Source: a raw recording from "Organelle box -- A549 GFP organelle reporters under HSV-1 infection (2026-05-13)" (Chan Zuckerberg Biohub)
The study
Live A549 human lung adenocarcinoma cells, each well carrying one GFP-tagged organelle marker, are filmed uninfected or with mCherry-tagged herpes simplex virus 1 (HSV-1) at MOI 3, on a spinning-disk confocal.

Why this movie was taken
It is one field of many in a collection pairing organelle reporters with infection; with this marker there are 16 infected fields (well C2) and 8 uninfected control fields (well D2). This is an infected-well field, not chosen for what it shows. Four panels show the same field: top left, GFP-MAP4 (microtubules), a maximum projection that may not span the cells' whole depth; top right, label-free phase reconstructed from brightfield, one plane; bottom left, viral mCherry, which fills infected cells, one plane; bottom right, Hoechst (DNA), one plane. There are 8 frames, at 0, 3, 6, 9, 12, 15, 18 and 21 h after virus was added; cells can move, divide or detach unseen between frames. Scale 0.352 µm per pixel. Fluorescence is shown at fixed contrast with gamma 0.7, and the brightest parts can saturate. Bleaching, drift and focus are uncorrected.

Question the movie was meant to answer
Do the microtubule marker, cell shape, nuclear DNA stain and viral mCherry signal change over 21 h after virus is added, and if so, when and in which cells?

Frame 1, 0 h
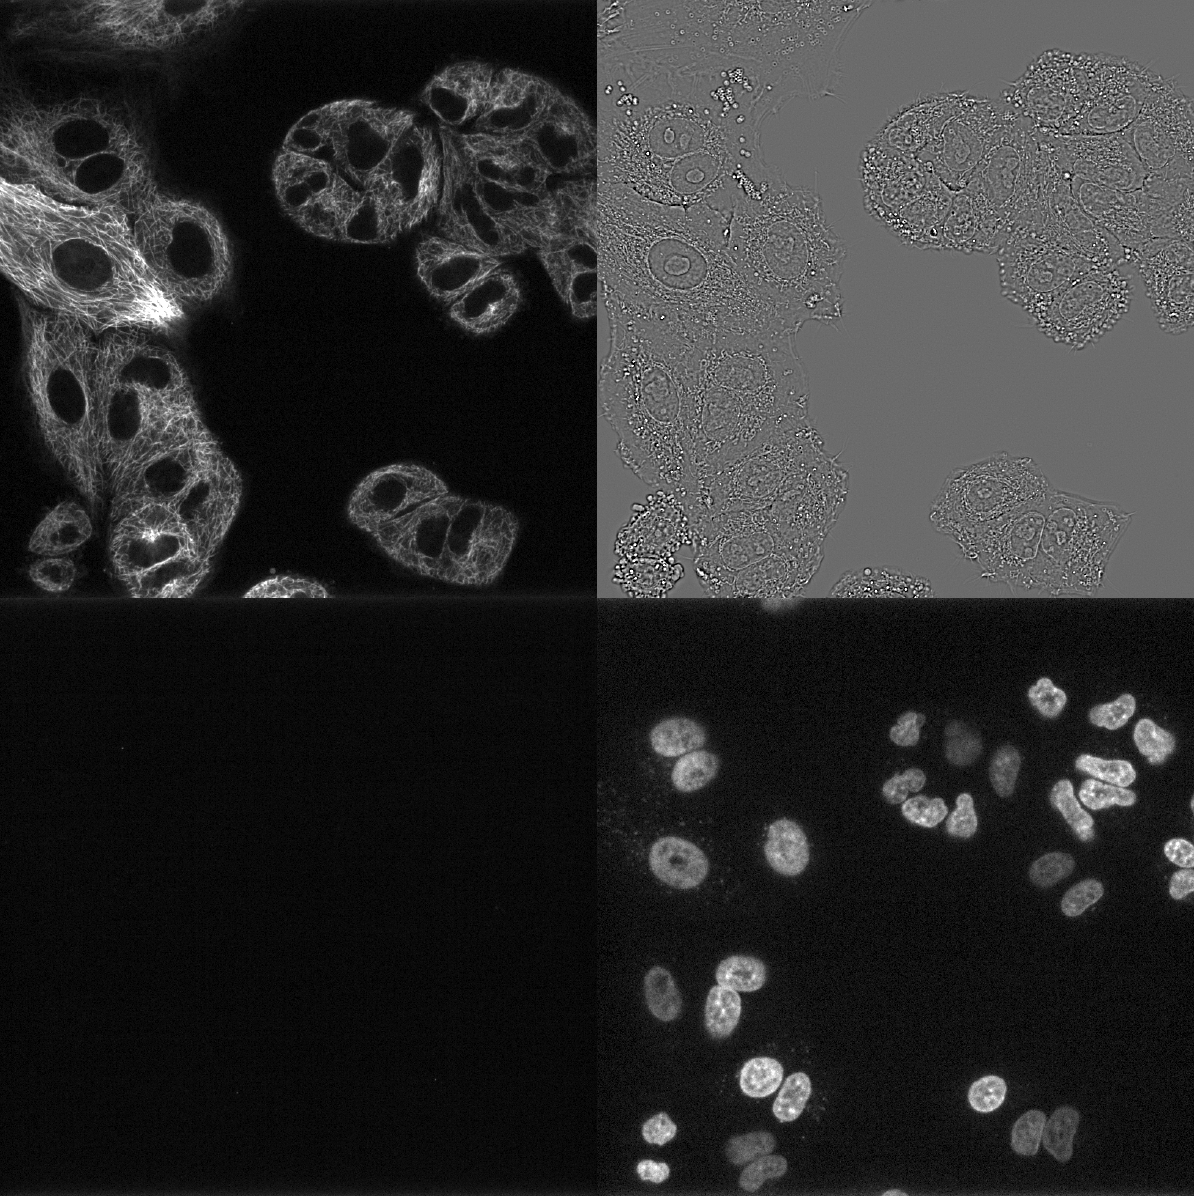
These A549 lung carcinoma cells are in interphase at the start, and no virus-driven gene expression is detectable yet. They grow as epithelial islands, with broad, flat cells in one group and tightly packed cells in others. GFP-MAP4 binds along microtubules, the tracks for organelle transport, and here it marks dense filament networks that run around the nuclei and out to the cell margins. One spread cell is much brighter, with filaments converging at one tip, probably because it expresses more reporter, which can itself bundle and stabilise microtubules. Another has a bright focus beside its nucleus, perhaps a microtubule-organising centre.

Hoechst shows intact nuclei with textured chromatin and no clear mitotic figures. Several nuclei in the compact islands are already lobed or indented, and two small, granular cells sit at one edge, so neither feature can later be credited to infection by itself.

In other work, HSV-1 capsids ride dynein along microtubules to the nucleus, where viral DNA is transcribed and replicated, displacing host chromatin; cells later often round up. MOI 3 would nominally infect about 95% of cells, though not in synchrony. The empty mCherry panel fits virus just added: this reporter needs new viral gene expression, so it cannot show entry itself.

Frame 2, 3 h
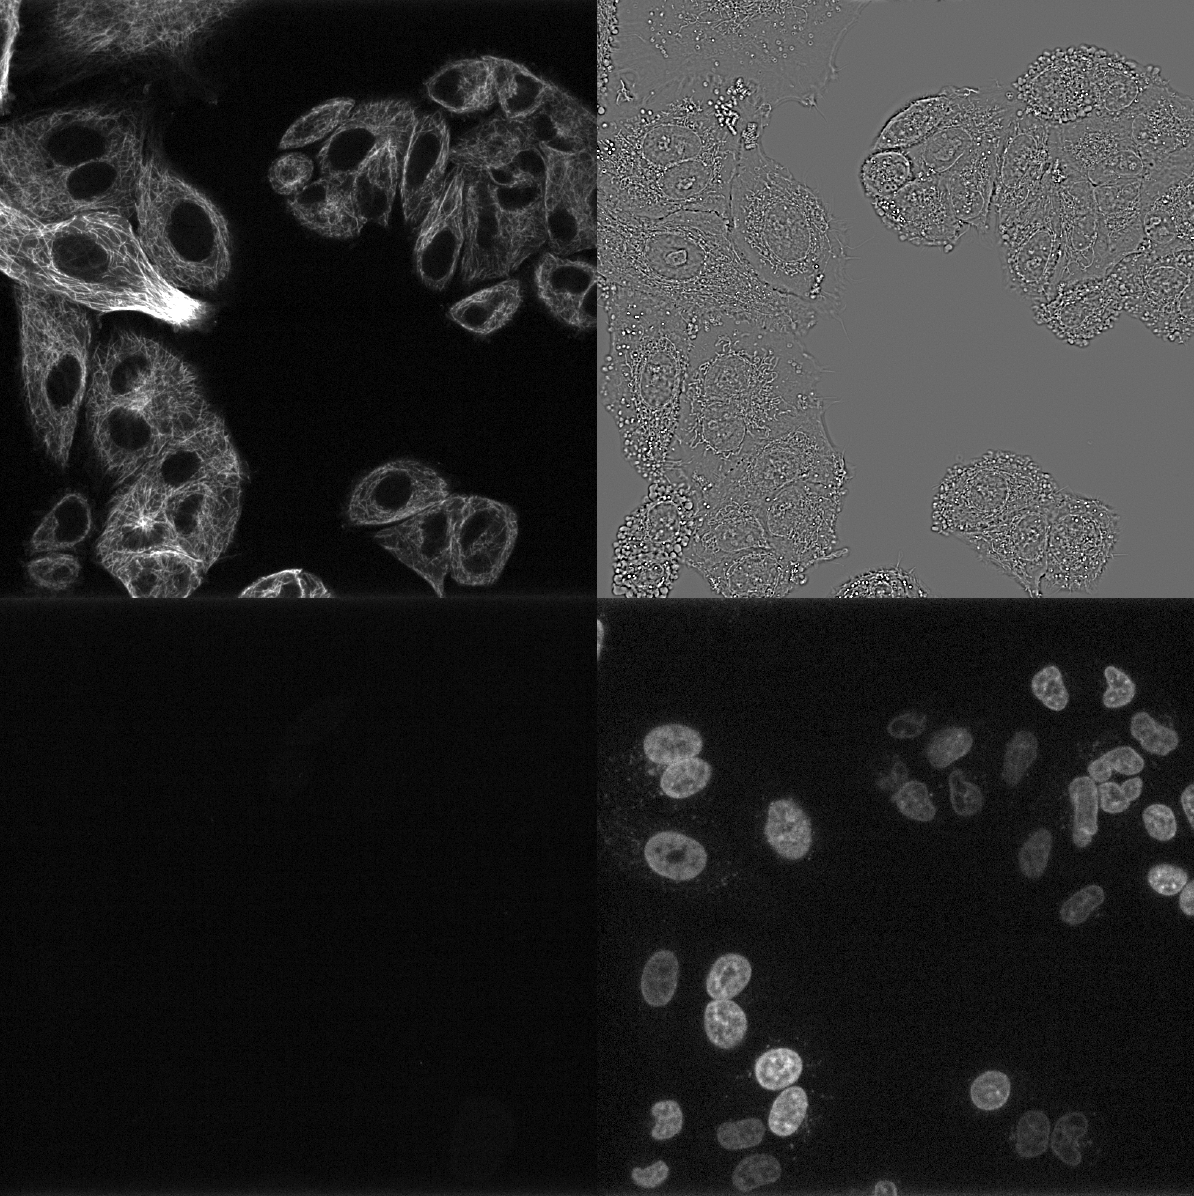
Viral gene expression has probably begun in a few cells. A barely detectable mCherry haze now fills an elongated cell at the free edge of the left compact island, its small round neighbour, and one cell of the isolated trio. Bleed-through is unlikely, because the much brighter MAP4 cell stays dark.

The nuclei of these cells have dim interiors, with Hoechst mostly at the rim in the trio cell. That would fit chromatin being pushed outward by early viral replication compartments, known from other HSV-1 work. However, the trio cell's nucleus was already dim at 0 h, many other nuclei have also faded, and focus or bleaching could contribute.

The left island has loosened: its cells have changed shape, clefts have opened between them, and one has rounded up. Early infection could cause this, but so could ordinary motility. Microtubules still form continuous networks in most cells. In the lower-left cell, the bright MAP4 focus seen beside the nucleus at the start is now a clear aster, supporting a microtubule-organising centre; it was there before any mCherry, so it is not an infection sign.

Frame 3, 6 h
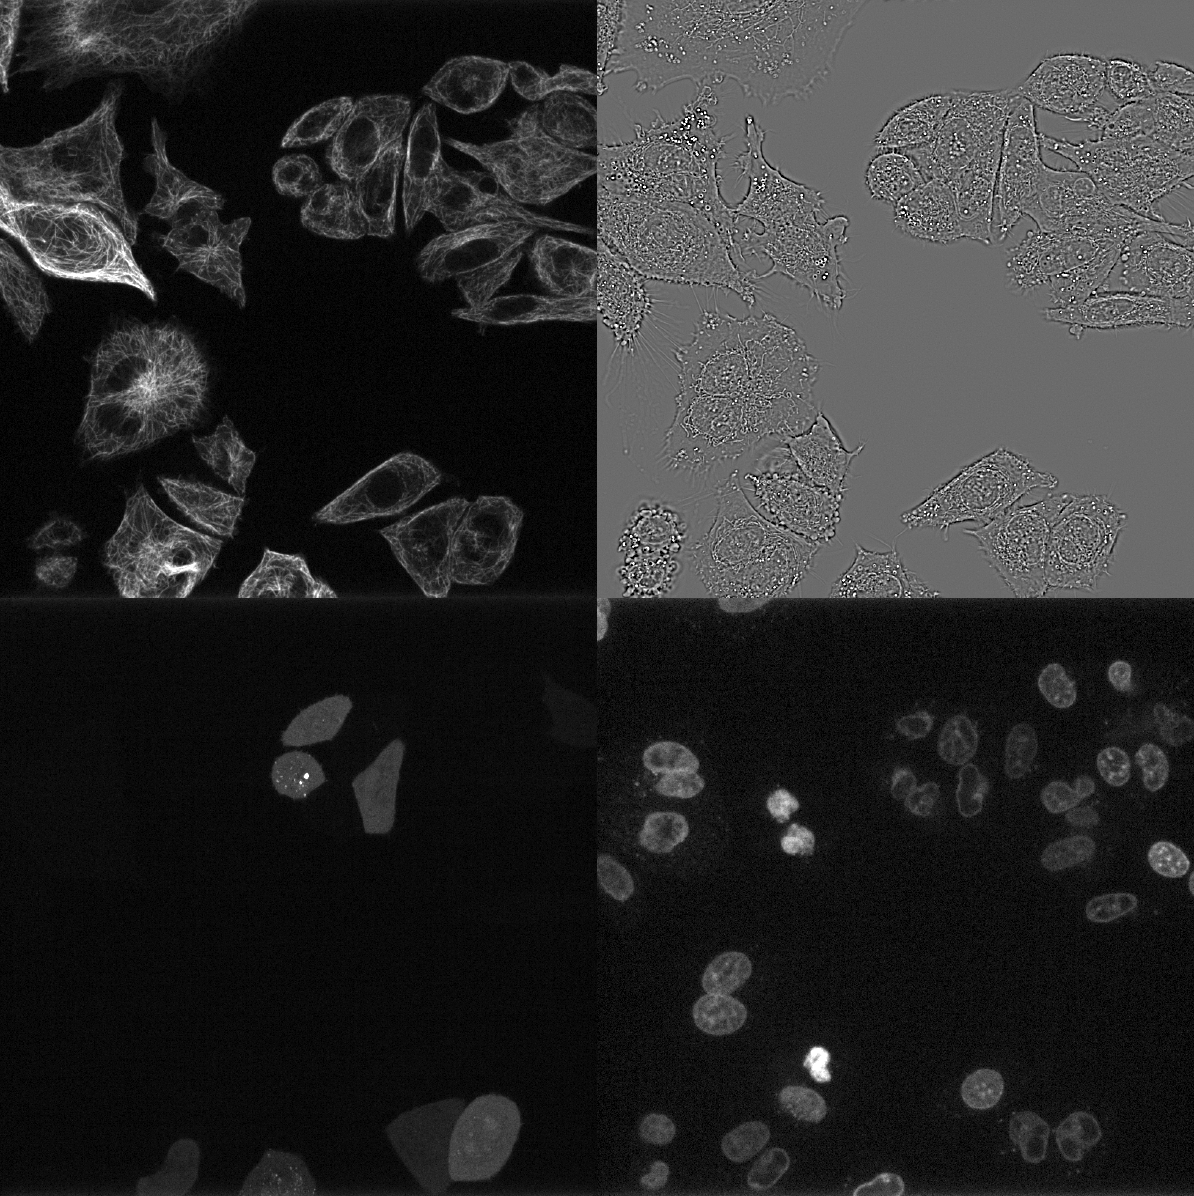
Viral gene expression is now clear but asynchronous: mCherry fills about eight cells at very different levels, with a bare trace in the bright MAP4 cell and its upper neighbour. The 3 h haze was genuine: the left island's elongated cell, its round neighbour (with bright puncta, perhaps aggregates) and one trio cell have brightened. A second trio cell now glows too, while the third stays dark.

That trio strengthens the chromatin idea: both mCherry-positive nuclei have hollow interiors and Hoechst-bright rims, whereas the dark cell's nucleus stays evenly filled. Similar nuclei in some mCherry-dark cells may reflect infection below detection, or ordinary variation.

Cells have contracted and pulled apart into angular or spindle shapes, including many without mCherry. Uninfected fields do the opposite over these hours, spreading to cover more of the surface, so exposure to virus is the likelier cause; the dark cells may be infected below detection, or responding to signals or stress. Microtubules have rearranged but persist, even in infected cells.

Beside the bright MAP4 cell, one large mCherry-dark cell has been replaced by two small ones with compact nuclei, probably recent daughters. Another compact nucleus, in a flat cell with interphase-like microtubules, may instead be dying.

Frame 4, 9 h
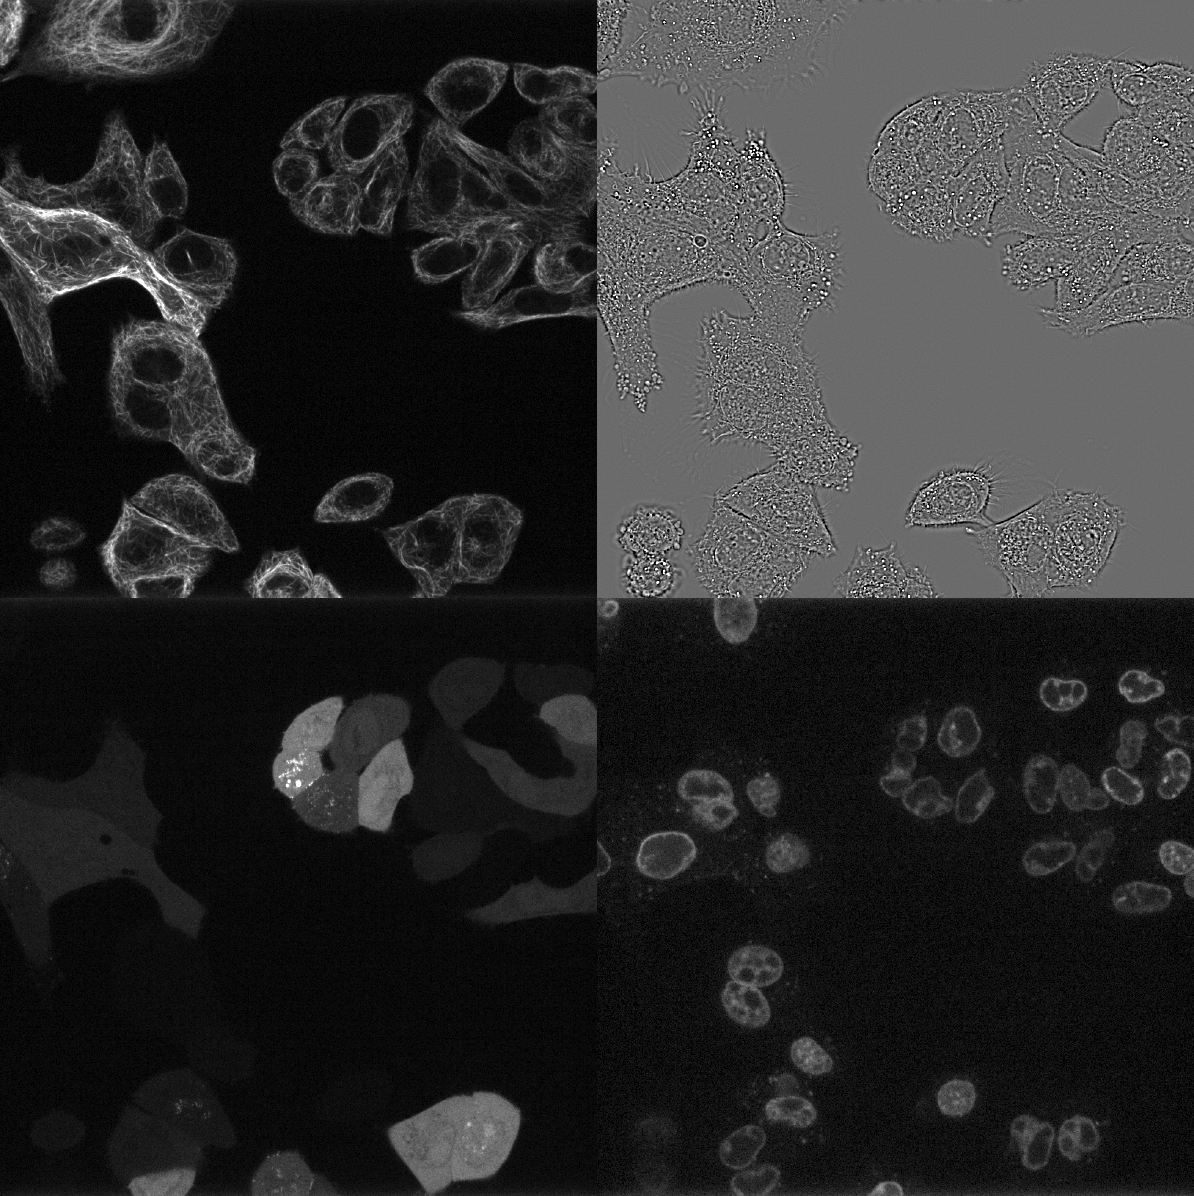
Viral gene expression has spread to most cells, although its levels still differ widely, as expected from unsynchronised infections; in other HSV-1 work onset varied by more than 3 h between cells [PMC5671993]. mCherry now fills the whole left island and two trio cells, and it is fainter across much of the right island and in the bright MAP4 cell. That cell was dark at 3 h despite its strong GFP, so bleed-through is unlikely. Its nucleus has also become hollow with a sharp Hoechst rim, linking chromatin displacement to viral expression within a single cell. Similar nuclei in the right island fit early replication compartments, though these are not labelled. A first trace of mCherry also marks the two-nucleus cell, its small neighbour, the trio's third cell and the upper granular edge cell.

Microtubules persist even in the strongest expressers. The radial array in the two-nucleus cell has given way to filaments curving around its nuclei just as its mCherry becomes detectable; infection may drive this, but one cell cannot show it. The trio's third cell has shrunk, leaving retraction fibres, while its nucleus stays filled.

The probable daughters' nuclei have roughly doubled in area as they decondense, supporting recent division. The compact nucleus I suspected was dying now looks ordinary too, and a faint, out-of-focus nucleus lies near it, so late mitosis is likelier.

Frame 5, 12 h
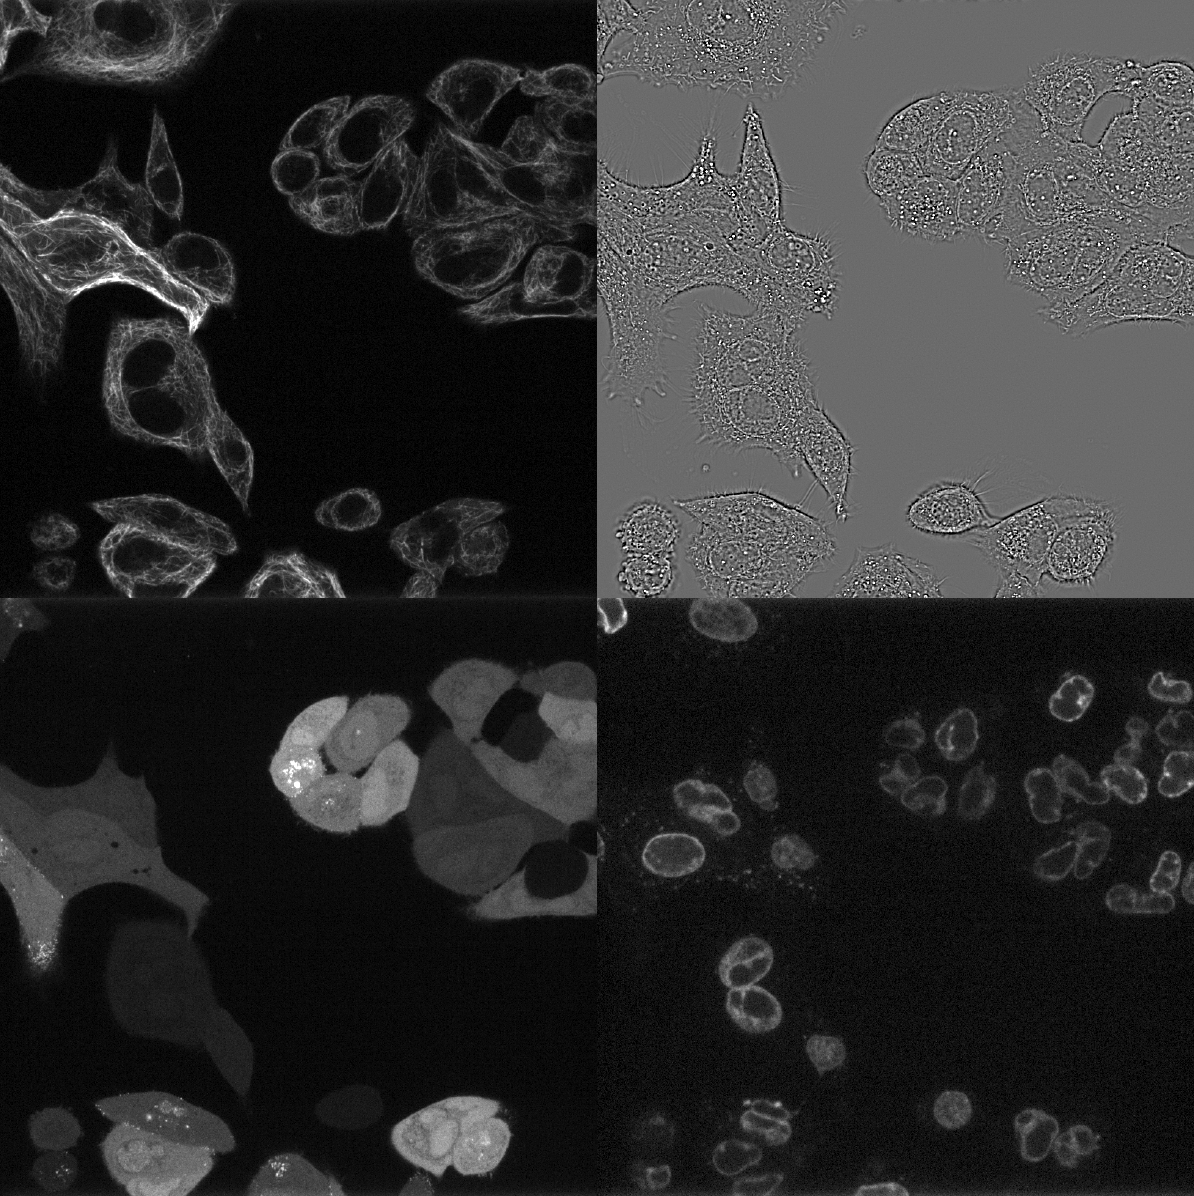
Viral gene expression has now reached nearly every cell, with late starters brightening while early ones continue. The two-nucleus cell and the trio's third cell, at trace level at 9 h, are now plainly mCherry-positive. The lower granular edge cell has joined its upper neighbour, so both can still make protein. The probable daughters and the flat cell at the top edge stay dark, the daughters with evenly stained nuclei.

Two right-island cells have probably fused. At 9 h one was mCherry-positive and its neighbour dark, with separate MAP4 outlines; now one even mCherry level spans both nuclei, inside a single MAP4 ring. A matching late rise in the dark cell is less likely, because the outline between them has gone too. HSV-1 glycoproteins drive such fusion in other work.

The two-nucleus cell strengthens the chromatin link: as its mCherry rises, the small round voids in its nuclei, probably nucleoli, give way to larger cavities with Hoechst-bright rims and bands. The trio's third cell still has an evenly filled nucleus, so reporter onset can precede visible chromatin displacement.

mCherry is brighter in many nuclei than in the cytoplasm, perhaps because a small freely diffusing protein enters them easily. In the strongly positive trio pair, one cell has rounded up, its microtubules curving around the nucleus, and the other's network looks sparser. This may be early cytopathic change, but other bright expressers keep their networks.

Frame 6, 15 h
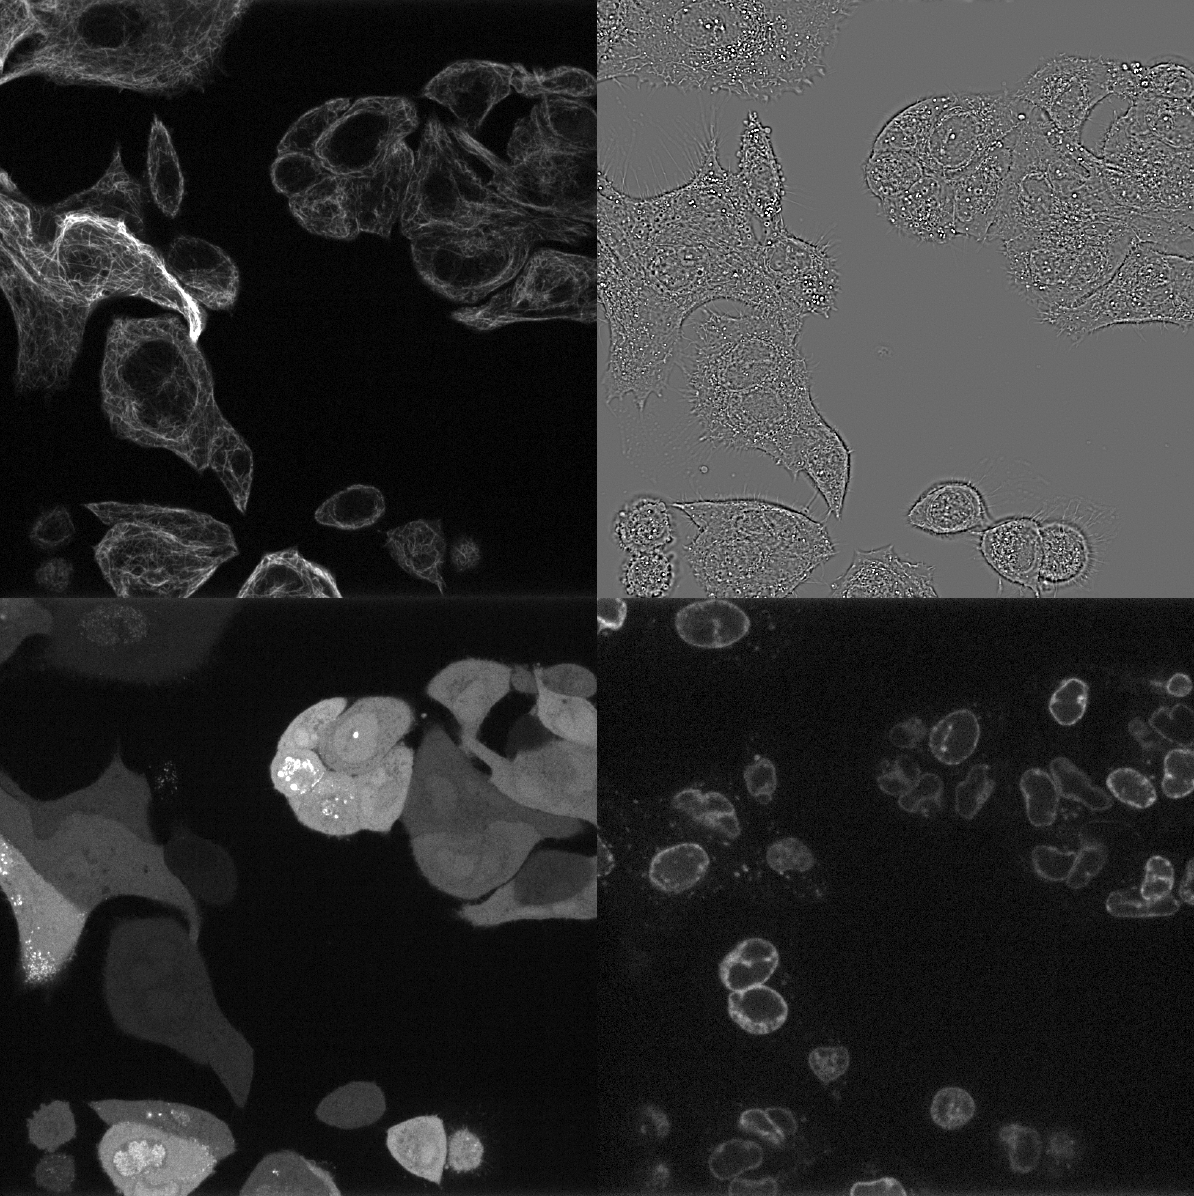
Infection is now both recruiting the last cells and damaging the earliest ones. mCherry has appeared in the large flat cell at the top edge and in one probable daughter, and has risen strongly in a right-island cell that was barely above background at 12 h. The daughter's presumed sister shows only fine puncta over its nucleus, with no diffuse signal, yet that nucleus has already hollowed to a Hoechst rim. Chromatin displacement can therefore also come before diffuse reporter. The flat cell has nuclear puncta too, perhaps viral assemblies that gather the reporter. As its mCherry appears, its thick ring of microtubules thins to sparse filaments over a MAP4 haze, so microtubule change is not confined to early expressers.

The two strongly positive trio cells have contracted, from about 990 to 600 µm² together, leaving retraction fibres. The smaller has rounded into a ball whose MAP4 is a dim haze without clear filaments, making cytopathic change likelier, though focus may contribute. The third keeps its network and evenly filled nucleus as mCherry rises.

In the two-nucleus cell, the lower nucleus's cavities have enlarged into one, pushing chromatin further to the rim while mCherry remains low. Chromatin displacement therefore does not simply track reporter level.

In the left island, mCherry levels have evened out and some boundaries have blurred. Cell fusion is possible, but tighter packing and similar expression could look alike.

